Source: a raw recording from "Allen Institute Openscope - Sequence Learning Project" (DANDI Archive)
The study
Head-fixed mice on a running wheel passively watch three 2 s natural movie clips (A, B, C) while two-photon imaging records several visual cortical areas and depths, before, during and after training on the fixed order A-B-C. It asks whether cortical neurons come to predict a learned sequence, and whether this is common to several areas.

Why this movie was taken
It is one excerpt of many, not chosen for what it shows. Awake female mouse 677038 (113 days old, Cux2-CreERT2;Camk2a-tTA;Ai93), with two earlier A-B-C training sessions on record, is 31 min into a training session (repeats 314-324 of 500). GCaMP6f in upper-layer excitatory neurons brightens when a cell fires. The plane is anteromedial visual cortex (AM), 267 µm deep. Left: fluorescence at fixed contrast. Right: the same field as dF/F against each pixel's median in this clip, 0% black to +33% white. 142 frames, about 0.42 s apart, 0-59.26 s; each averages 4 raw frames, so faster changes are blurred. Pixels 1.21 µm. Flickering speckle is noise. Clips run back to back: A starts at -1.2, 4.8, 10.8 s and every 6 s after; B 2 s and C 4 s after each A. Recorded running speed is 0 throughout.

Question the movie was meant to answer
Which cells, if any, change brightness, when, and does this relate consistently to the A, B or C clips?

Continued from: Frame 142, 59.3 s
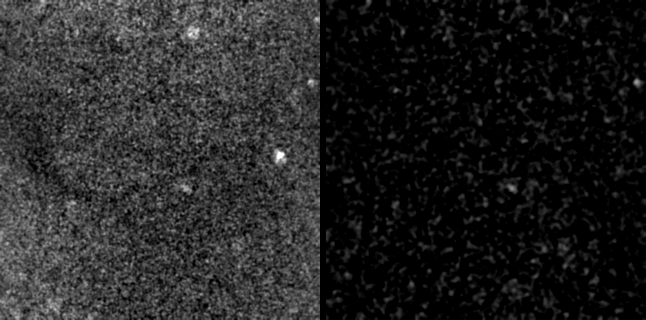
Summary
In AM, layer 2/3 excitatory neurons combine visual and recurrent input. Spiking lets calcium in, and GCaMP6f reports it as a rise followed by decay as calcium is cleared. In this stationary mouse, visible firing was sparse and staggered. Two cells active in A at 0 s faded in early B. The strongest cluster came in one B (7.6-8.4 s), when several cells fired in turn, one into C, and stayed quiet in the next B. One edge cell fired at 2.9 s (C), 5.9, 17.2 and 24.0 s (A), 27.3-28.2 s (C) and weakly at 43.7 s (B). Another small soma burst at 15.1 s (C), 37.0 s (B) and 58.4 s (C). A mid-field neuron fired repeatedly from 16.8 s on, longest from late C through A into B (28.2-32.8 s). Meanwhile the background rose early and fell late in most clips. It added the same brightness to the vessel shadow as to bright tissue, so screen light is the cause rather than neuropil calcium. The two persistently bright cells never burst.

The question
Several cells change brightness, but none relates consistently to A, B or C. The B bursts at 7.6-8.4 s did not return at 12.8-14.8 s. The early-A candidate also fired in C and was silent in the As after 24.8 s. The cell beside the brightest soma fired at the same point of two successive Bs (50.0 and 55.9 s), but not in the seven Bs from 6.8 to 42.8 s, and it fired in A at 5.9 and 23.5 s. When the traces of the seven clearest cells were slid against the clip clock, clip tuning as strong as the real one arose in 11-78% of shifts. Only the background follows the clips each cycle.

The movie answers partly: every frame was examined, but about ten cycles cannot exclude weak or unreliable tuning. Quiet does not mean silent, either: in V1 neurons of this mouse line, images degraded to population quality revealed only about 16% of single spikes and 24% of two-spike events (PMC8060029). The movie cannot test prediction, since order never changes.

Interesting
1. The mid-field neuron fires in six of the seven Bs from 18.8 s, yet in none of the first three, and also in five of the eight As from 16.8 s. It may be one cell drifting with internal state or recurrent input, with a weak B tendency (low confidence; a match this good arose in a quarter of shifts). Traces over all 500 repeats, compared with pupil size and clip time, would test this.

2. The two persistently bright cells stay within about 10% dF/F while active cells exceed 30%. They may have high indicator expression, sustained calcium or poor health; I am unsure which. A GCaMP-filled nucleus would point to overexpression or damage, as in cultured neurons (PMC5904127). Their positions hold to about 1 µm, so sideways movement does not explain the small signals elsewhere; slow focal drift would need a z-stack.

3. The background is a record of the screen. In another session of this mouse with shuffled clips, each clip kept nearly the same brightness time course and a grey screen held it steady (high confidence in screen light). It should be subtracted before dF/F, because otherwise it mimics a field-wide response to every clip onset. Playing the clips with the laser off would give the exact correction and show whether any neuropil response remains.

